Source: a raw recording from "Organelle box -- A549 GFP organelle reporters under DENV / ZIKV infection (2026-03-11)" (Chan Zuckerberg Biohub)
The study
Live A549 human lung adenocarcinoma cells, each well carrying one GFP-tagged organelle marker, were imaged every 6 h on a spinning-disk confocal, either uninfected (two wells) or infected with Dengue or Zika virus. The collection allows organelles and cell shape to be compared across these conditions.

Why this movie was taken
It is one field of uninfected control well A2, one of 17 uninfected fields with this marker (9 each for Dengue and Zika). Nobody chose it for what it shows. Left panel: GFP-tagged LAMP1, a lysosome marker, as a maximum projection that may not span the whole cell depth, shown with gamma 0.7; the brightest parts can saturate. Right panel: label-free phase of the same field, one plane, reconstructed from brightfield. No channel reports infection. 0.353 µm per pixel. Only 4 frames, at 0, 6, 12 and 18 h after the first frame; the archive says only that filming began a few hours after virus was added to the infected wells. Cells can move, divide or detach unseen between frames. Contrast is fixed; bleaching, drift and focus are uncorrected.

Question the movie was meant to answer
In uninfected cells, do the LAMP1 signal and its distribution, and the cells' number, shape and position, change over 18 h, and if so how?

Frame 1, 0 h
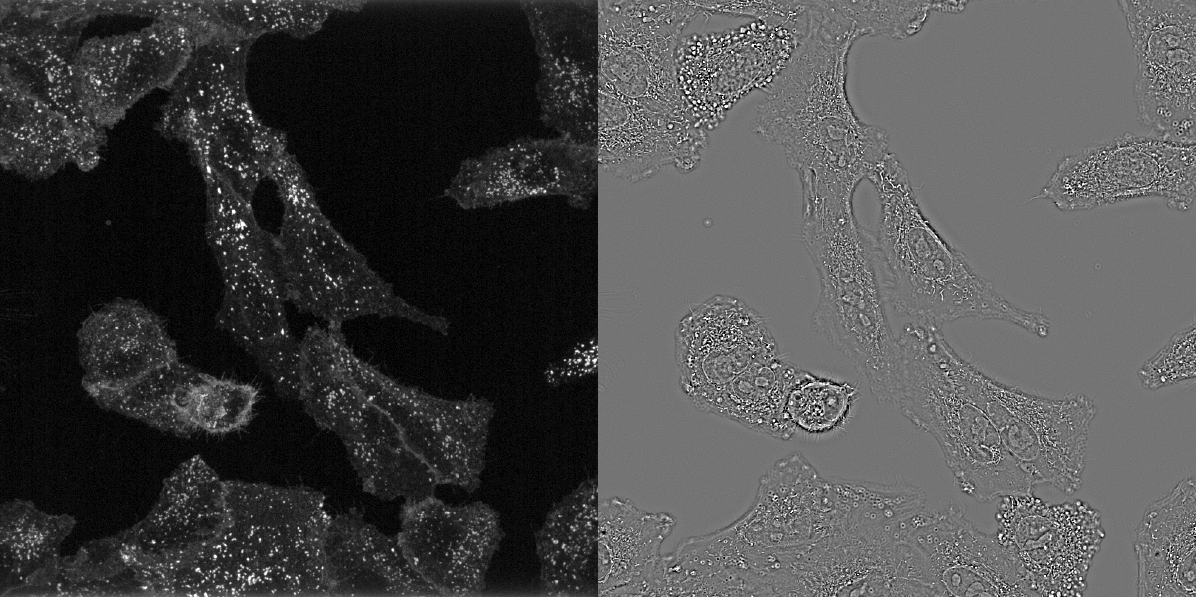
These A549 cells, which come from a lung adenocarcinoma, grow as adherent epithelial-like sheets, and here they are subconfluent: islands of flat cells, bridged by a chain of elongated cells, cover about half the field, with bare substrate for spreading and migration. LAMP1 is a heavily glycosylated membrane protein of late endosomes and lysosomes, the compartments that degrade endocytosed and autophagic cargo. Motors generally carry these organelles along microtubules, toward the cell centre or the periphery. In this field each cell holds many separate LAMP1 puncta, scattered through the cytoplasm with local clusters, some near the nucleus, and sparser over the nuclei. LAMP1 also faintly marks cell edges, fine protrusions and contacts between neighbours, so some tagged protein is at the plasma membrane, as expected because much newly made LAMP1 reaches lysosomes by way of the surface [PMC13193097]; lysosome fusion there or overexpression could add to this.

The cells are not uniform. One small, rounded cell at the end of a short cluster, beside two flat cells with one nucleus each, has strong surface LAMP1 and bristling protrusions; it may be entering or leaving mitosis, or loosening its attachment. Two others, one in the upper island and one at the bottom, are crowded with refractile round bodies that scallop the cell margin, so many are probably plasma-membrane blebs, although lipid droplets or vacuoles could lie among them. Without virus, the next 18 h should show how much lysosomes, cell shape and cell number vary through ordinary growth, migration and time in culture.

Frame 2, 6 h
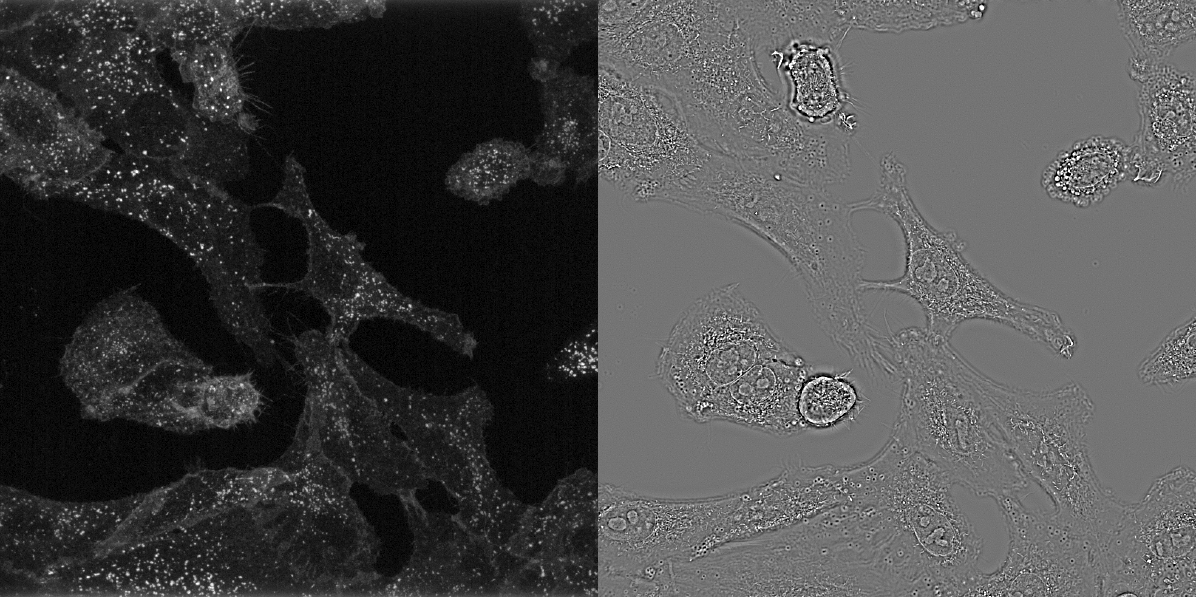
The cells are rearranging by migration and by changing their contacts. Two neighbours in the bridging chain have pulled apart: one has narrowed into a spindle with several arms, still tied to the other by thin LAMP1-marked strands. These are probably remnants of their contact, stretched as the cell bodies contracted and moved. Meanwhile the lower pair has spread into the bottom island, closing most of the gap, so the sheet gains contacts as the chain loses them. In the right-hand group one elongated cell has shortened into a compact, bumpy-edged body still linked to its neighbour, so contraction is not limited to the chain.

The small rounded cell is still round and bristling beside its two flat neighbours, each of which still has one nucleus. Mitosis averaged about 45 min across seven human and mouse lines [PMC5077699], so if this is the same cell, weak attachment or a stalled division now fits better than normal mitosis. A second compact, fringed cell has appeared at the upper island, perhaps rounding for division or retracting.

LAMP1 puncta remain dispersed in most cells but are dimmer across the field, not just in the chain: the brightest class has fallen by about a third per unit cell area. Thinner, spreading cells, protein turnover, focus or bleaching could each contribute.

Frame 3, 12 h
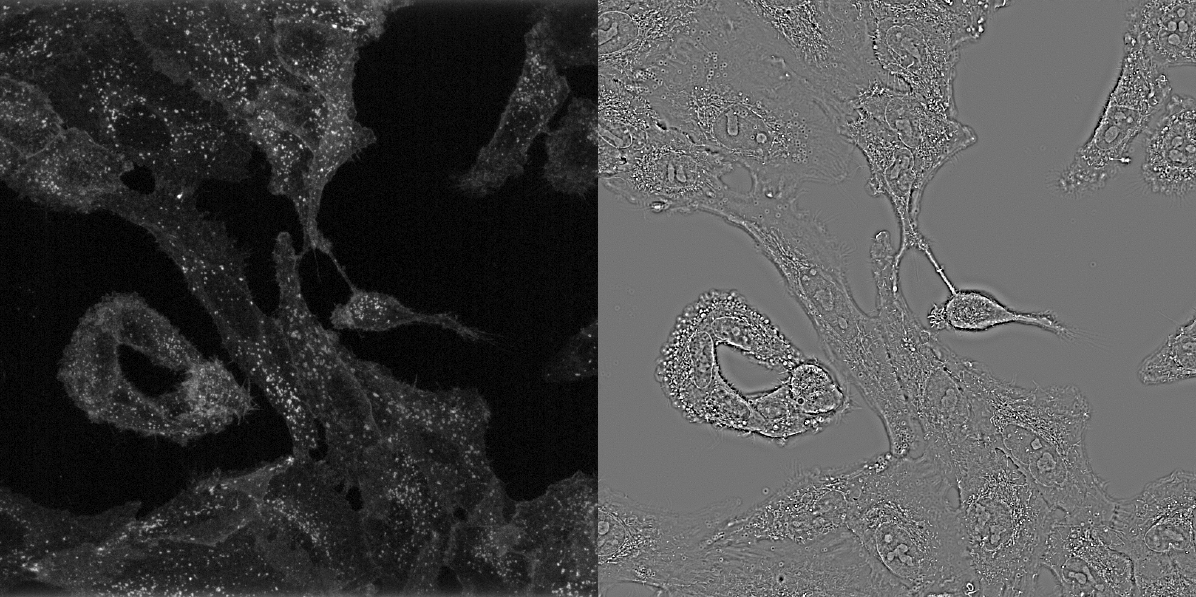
Cells are dividing as well as exchanging contacts. The small isolated cluster, which had two flat cells beside its rounded one, now has four flat nuclei arranged around a patch of bare substrate of about 220 µm². Its cell-covered area has hardly changed, so both flat neighbours probably divided unseen in this interval, and their daughters have not yet filled the centre. Round bumps now stud the cluster's outer margin, probably blebs; blebbing can accompany mitosis and locomotion [PMC4632591]. The rounded cell persists with a weaker phase rim, but it has not clearly flattened or divided.

Elsewhere the long cell from the upper island now reaches the lower sheet and lies alongside its cells, where a gap has also nearly closed. The multi-armed spindle cell has probably become the compact cell nearby: it has lost its broad arms but keeps a trailing process and a thin LAMP1-marked tether to cells of the upper island, as if actomyosin contraction outpaced adhesion. Its LAMP1 puncta are crowded into the smaller body, so retraction alone could explain that density. The upper island's compact cell is gone and well-spread cells occupy its place; re-spreading, possibly after division, fits better than lasting detachment. The right-hand cell that had shortened is probably the one now long again.

LAMP1 puncta remain dispersed in most cells, with no field-wide perinuclear collapse, though they are dimmer again.

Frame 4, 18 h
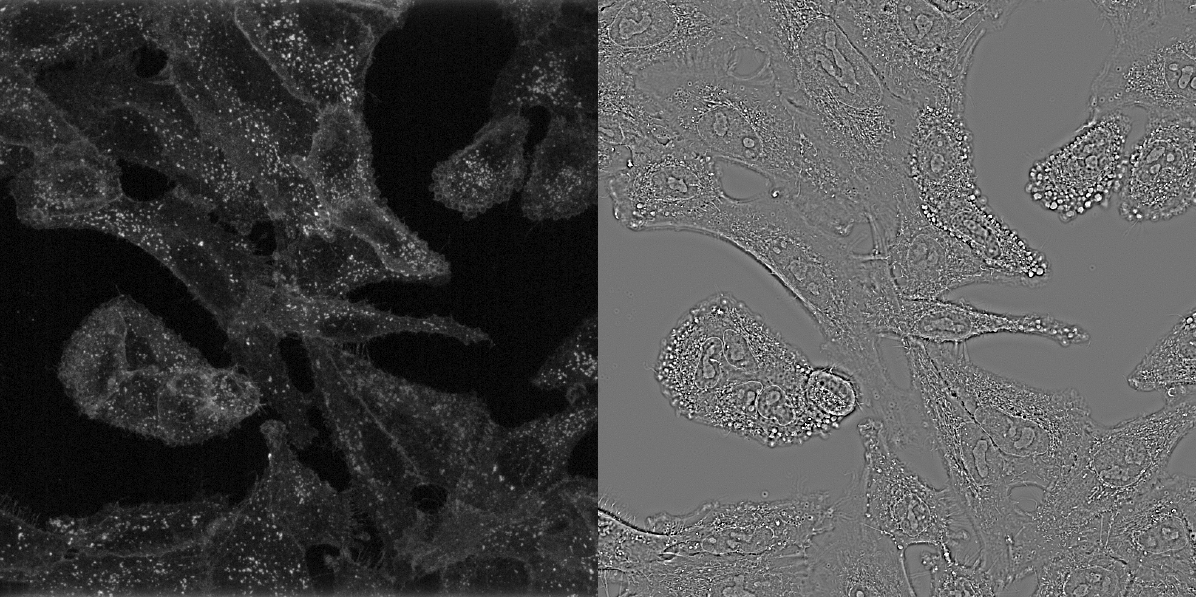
The cells have knitted the upper island and the bridging chain into one more continuous sheet, mainly by spreading and migrating into the gaps, and cells now cover about 70% of the field. The compact, tethered cell has probably re-spread into the spindle with a broad base among its neighbours and one long process, so its retraction was reversible. Joining is not uniform: near the lower sheet the long cell's contacts have rearranged, opening new gaps.

The ring cluster has closed over its central bare patch. Its four flat cells each show a nucleus and LAMP1 marks borders between them, which supports two completed divisions rather than cells with two nuclei. The rounded cell at its end keeps a sharp phase rim; it has outlasted its neighbours' divisions and its fate is unresolved.

Round bumps about 3 µm across, with LAMP1 shells and dim interiors, line one cell of the right-hand group, which has shortened again; similar bumps line two cells at the edge of the upper sheet and the ring cluster. These are probably plasma-membrane blebs from high contractility or stress, though vacuoles could look similar, and death is not shown.

Over 18 h, LAMP1 puncta stayed dispersed but their typical brightness fell by about a third while the diffuse signal barely changed. More nuclei are now visible than at the start; at least two of the additions probably came from division, but entry from outside also contributes.

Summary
These A549 cells form a loose epithelial-like sheet in which protrusion, contraction, adhesion and division continually remake contacts, while lysosomes move with the changing cell bodies. At 0 h, islands joined by a chain of elongated cells held dispersed LAMP1 puncta and fainter LAMP1 at cell edges. By 6 h, the chain had partly separated, leaving LAMP1-marked strands, while the lower pair joined the bottom island. A compact, fringed cell had appeared at the upper island but was not recognisable there at 12 h, when well-spread cells occupied that area. Between 6 and 12 h both flat cells of a small isolated cluster probably divided: two flat nuclei became four, arranged in a ring beside a persistently rounded cell. Also at 12 h, a probable later form of the chain's spindle cell was compact and tethered. By 18 h, the ring had closed with LAMP1-marked borders between its cells, the tethered cell had probably re-spread, and the upper island and chain formed a more continuous sheet, while gaps opened near the lower sheet. Much of this retraction was therefore reversible, although cell identities across 6 h gaps are inferred.

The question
Largely answered for shape and position, partly for LAMP1 and number. Cell shape, position and contacts clearly changed, and cell cover rose from about half to about 70% of the field. Nuclei counted by eye rose from about 20 to about 27; two divisions in the isolated cluster are well supported, but entry from outside and other unseen divisions cannot be separated. LAMP1 stayed punctate and dispersed in all four frames, with local crowding in compact cells and no field-wide perinuclear collapse. Puncta dimmed progressively, by about a third over 18 h, while the diffuse signal barely changed. Three other uninfected fields, one from this well and two from the second, also gained cell cover and lost 27–32% of punctum brightness, with diffuse signal down 11–15%, so this is not peculiar to this field. Neither uniform bleaching nor blur alone reproduces the dimming here. Dilution by growth and division, protein turnover, thinner cells or mixed imaging effects remain possible, so lysosome abundance cannot be judged.

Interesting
1. A rounded cell appears at the same end of the isolated cluster in every frame, apparently nestled against a neighbour at 12 and 18 h, while the flat cells beside it probably divided. It could be persistently poorly attached, arrested, or beginning cell-in-cell entry; my confidence in any one is low. Z-stacks every few minutes with membrane, DNA and E-cadherin labels would distinguish these.

2. Some cells carry refractile round bumps at their margins while flat neighbours have few, in different places in each frame. At 18 h the clearest bumps have LAMP1 shells and dim interiors, so blebs are the best reading; similar cells occur in two other uninfected fields. One right-hand cell was bumpy when compact at 6 and 18 h and less so when long at 12 h, if it is the same cell, suggesting cycles of contraction. Lipid droplets or lamellar bodies could still lie among the inner granules. Fast membrane and actin imaging, with a neutral-lipid dye, would test it.

3. Thin LAMP1-marked strands link separating cells at 6 and 12 h. They are probably retraction fibres or stretched contacts that might guide re-spreading, but open cytoplasmic bridges are possible. Fast actin imaging, dye-transfer tests and laser cutting would show continuity and tension.

